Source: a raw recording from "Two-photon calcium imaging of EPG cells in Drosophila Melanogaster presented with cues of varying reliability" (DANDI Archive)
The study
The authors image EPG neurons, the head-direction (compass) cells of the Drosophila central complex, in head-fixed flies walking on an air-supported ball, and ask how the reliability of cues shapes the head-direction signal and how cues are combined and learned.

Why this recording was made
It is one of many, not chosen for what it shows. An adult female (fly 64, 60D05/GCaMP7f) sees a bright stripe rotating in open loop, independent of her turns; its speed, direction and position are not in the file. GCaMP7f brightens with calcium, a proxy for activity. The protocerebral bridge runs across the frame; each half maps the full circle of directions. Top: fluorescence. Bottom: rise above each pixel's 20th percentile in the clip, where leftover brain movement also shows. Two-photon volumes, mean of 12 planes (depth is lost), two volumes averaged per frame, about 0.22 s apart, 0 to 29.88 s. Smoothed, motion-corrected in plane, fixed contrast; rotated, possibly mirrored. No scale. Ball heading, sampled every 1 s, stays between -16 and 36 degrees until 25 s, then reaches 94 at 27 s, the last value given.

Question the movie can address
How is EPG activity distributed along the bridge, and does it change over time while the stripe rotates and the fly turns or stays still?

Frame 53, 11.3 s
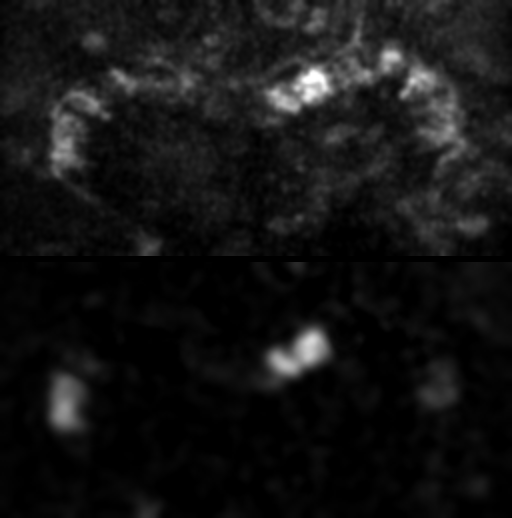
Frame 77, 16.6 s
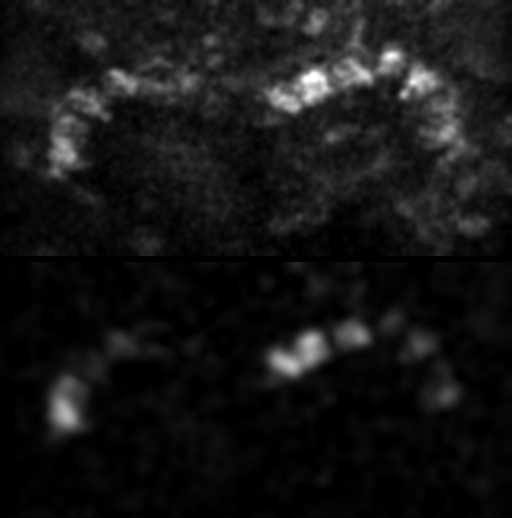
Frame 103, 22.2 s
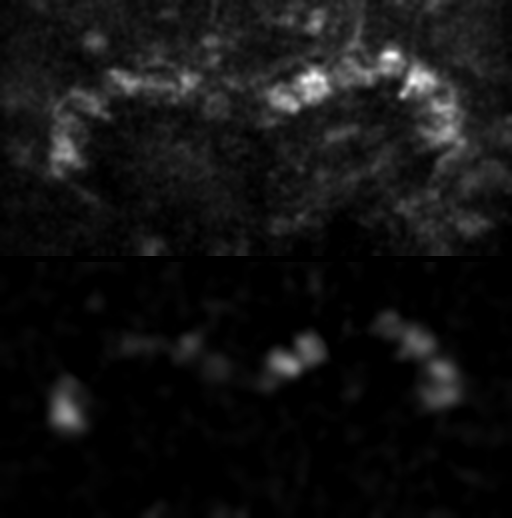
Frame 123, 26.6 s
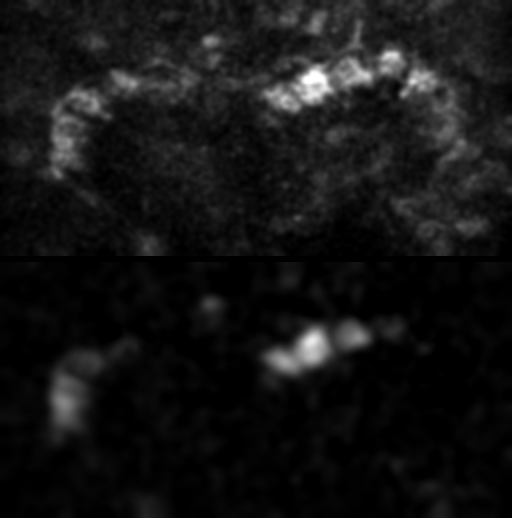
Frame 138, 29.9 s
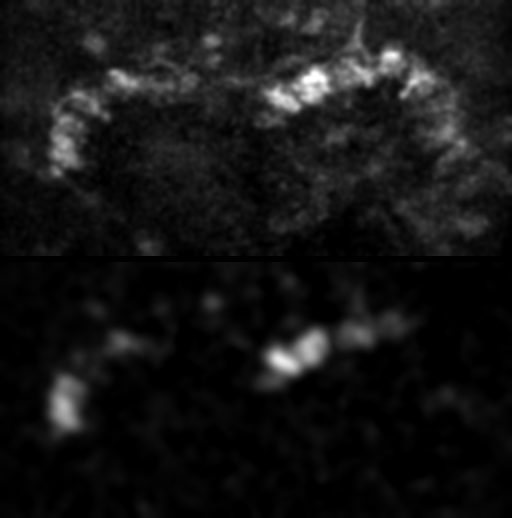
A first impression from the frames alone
Bump strength waxes and wanes with turning while the 1.9 s rhythm keeps going. Seen: the mid-arch pulses are strong and wide at about 2-7 s, narrow and dim near 10-14 s, strong again at 15-22 s, dim at 23-25.5 s, and strong at 27-29 s. Their spacing stays near 1.9 s. From the background and notes: both dim spells fall where sampled heading is nearly constant, and strength returns when heading changes. Established: EPG bump amplitude rises with rotational speed in other work. Inference: one input, probably visual, sets bump timing, while a state or self-motion input sets its gain. The later recovery argues against bleaching. With only two troughs about 12 s apart, a slow internal fluctuation unrelated to behaviour is an equal rival.

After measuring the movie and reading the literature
Compass signal fades when the fly stops turning
While a stripe circles the fly, the activity peak in her compass cells keeps the same rhythm but weakens in two spells when she is barely turning and recovers as she turns again, which fits a link between turning speed and peak strength that earlier studies already reported.

EPG neurons carry a bump of activity that normally stands for heading. Here a stripe circles the fly and bridge activity pulses every 1.90 s throughout the clip, in all 15 cycles. If one cycle is one lap, that is 189 deg/s, near the fastest speeds in the paper's protocol; the stripe's role is inferred, as its position is not in the file.

The waxing and waning is real. Mean bridge dF/F per cycle goes from 0.6 to 0.35, back to 0.57, down to 0.36 and up to 0.52, in both halves. Two recoveries exclude bleaching. Outer right glomeruli brighten while mid ones fade, so it is not uniform dimming. Part of the narrowing at mid-arch is a change of path, from swings that dwell there to full laps, but within the middle epoch amplitude still follows turning (r 0.75-0.80, 9 cycles).

The cause is less secure. No calcium-independent channel exists. Regressing out a background region removes the pooled relation with turning (r 0.06-0.19, p 0.13-0.36). That may overcorrect, since background probably includes out-of-focus EPG light and moves only 2-5% while the bridge moves 12-29%, but an optical share cannot be excluded: plane averaging hides depth movement.

Without that correction, 5 of 6 still runs dip at zero lag and 6 of 6 one second later; pooled r over five movies is 0.37 (p 0.02) at zero lag and 0.50 (p 0.003) at +1 s. Without this movie it is 0.32 (p 0.04) and 0.42 (p 0.01). In the three other flies alone it is not significant (p 0.05-0.09). The repeat is clear in 2 of 4 other open-loop movies: this fly's second trial and fly 66. Fly 62 does not support it, and fly 30 never stops and shows no relation. One-second heading samples cannot separate turning from walking or arousal.

So a movement-related gain is the best reading, at about 65%, and a behaviour-independent fluctuation is a weaker rival than the first reader thought but still alive. Separate timing and gain inputs remain untested here. The relation itself is published: EPG bump amplitude rises with angular velocity (PMC5440168) and with rotational speed, dependent on turn-locked ExR2 dopamine neurons (PMC9729112); a 2025 preprint plots it again. The source paper, in the passages read, does not report it. What is left is a clean single-fly example in the bridge, with rhythm kept and gain lowered. Confirmed as seen, ordinary in kind, low novelty.

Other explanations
1. Optical change linked to movement (z shift, brightness): about 12%. For: background co-varies (detrended r 0.83) and removing it removes the relation. Against: a 2-5% background drop is too small to be a uniform dimming of 12-29%; one group of glomeruli rises.
2. Slow fluctuation unrelated to behaviour: about 13%. For: only two troughs, no significant zero-lag test in this movie, flies 62 and 30 show nothing. Against: pooled test and still runs in two further movies.
3. Trajectory change plus slow indicator: about 10% as main cause; a real contributor to pulse width. Bump speed correlates negatively with amplitude here (r -0.48 to -0.58), but turning keeps beta 0.57-0.66 with bump speed and time as covariates. In fly 66 the peak is predicted better by bump speed, with positive sign.
4. Bleaching: under 2%; amplitude recovers twice.
5. Walking or arousal rather than turning: not separable; a variant of the main explanation.

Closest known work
Nearest: PMC9729112 (passages opened; Fisher et al. 2022). Fig. 4d,e: EPG bump amplitude correlates with rotational speed, stated as confirming earlier reports; ExR2 silencing almost eliminates it. Same relation and indicator; they imaged the ellipsoid body and their open-loop bar moved at about 18 deg/s.
PMC5440168 (passages opened; Turner-Evans et al. 2017). Fig. 9D,E: EPG bump amplitude, not half-width, varies with angular velocity in the ellipsoid body; bridge transients also grow with turn speed.
PMC12724720 (passages opened; 2025 preprint). PVA magnitude plotted against rotational speed, Extended Data Fig. 1e.
PMC10168698 (not opened, abstract only): brain-wide activity rises with walking.
Left as new: only the setting, a bridge recording with a bump cycling at about 190 deg/s whose rhythm outlasts the drop in gain. I found no passage showing that case.

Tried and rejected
Measurements against the reading: single-movie zero-lag tests not significant; relation lost after background regression; not significant in the other three flies alone; fly 62 near zero and fly 30 near zero for mean amplitude; best lag 1-2 s, longer than the published 0.2-0.3 s; lag +1 s was first noticed in these data, so its p values are optimistic; fly 66 peak amplitude follows bump speed better than turning; closed-loop movie unclear.
Rejected: bump trajectory as the sole cause; linking the swing/lap switch to turning. 'Structural' boxes were unusable as controls, as some are probably EPG somata or neurites.
Processing: averaging 12 planes hides depth movement; averaging two volumes (0.22 s) and GCaMP decay lower fast-moving peaks; the 30 s excerpt gives only two troughs; per-clip percentile baselines and fixed contrast are constant in time, so they cannot create the waxing. Winding counts are approximate, since midline glomeruli are poorly sampled.

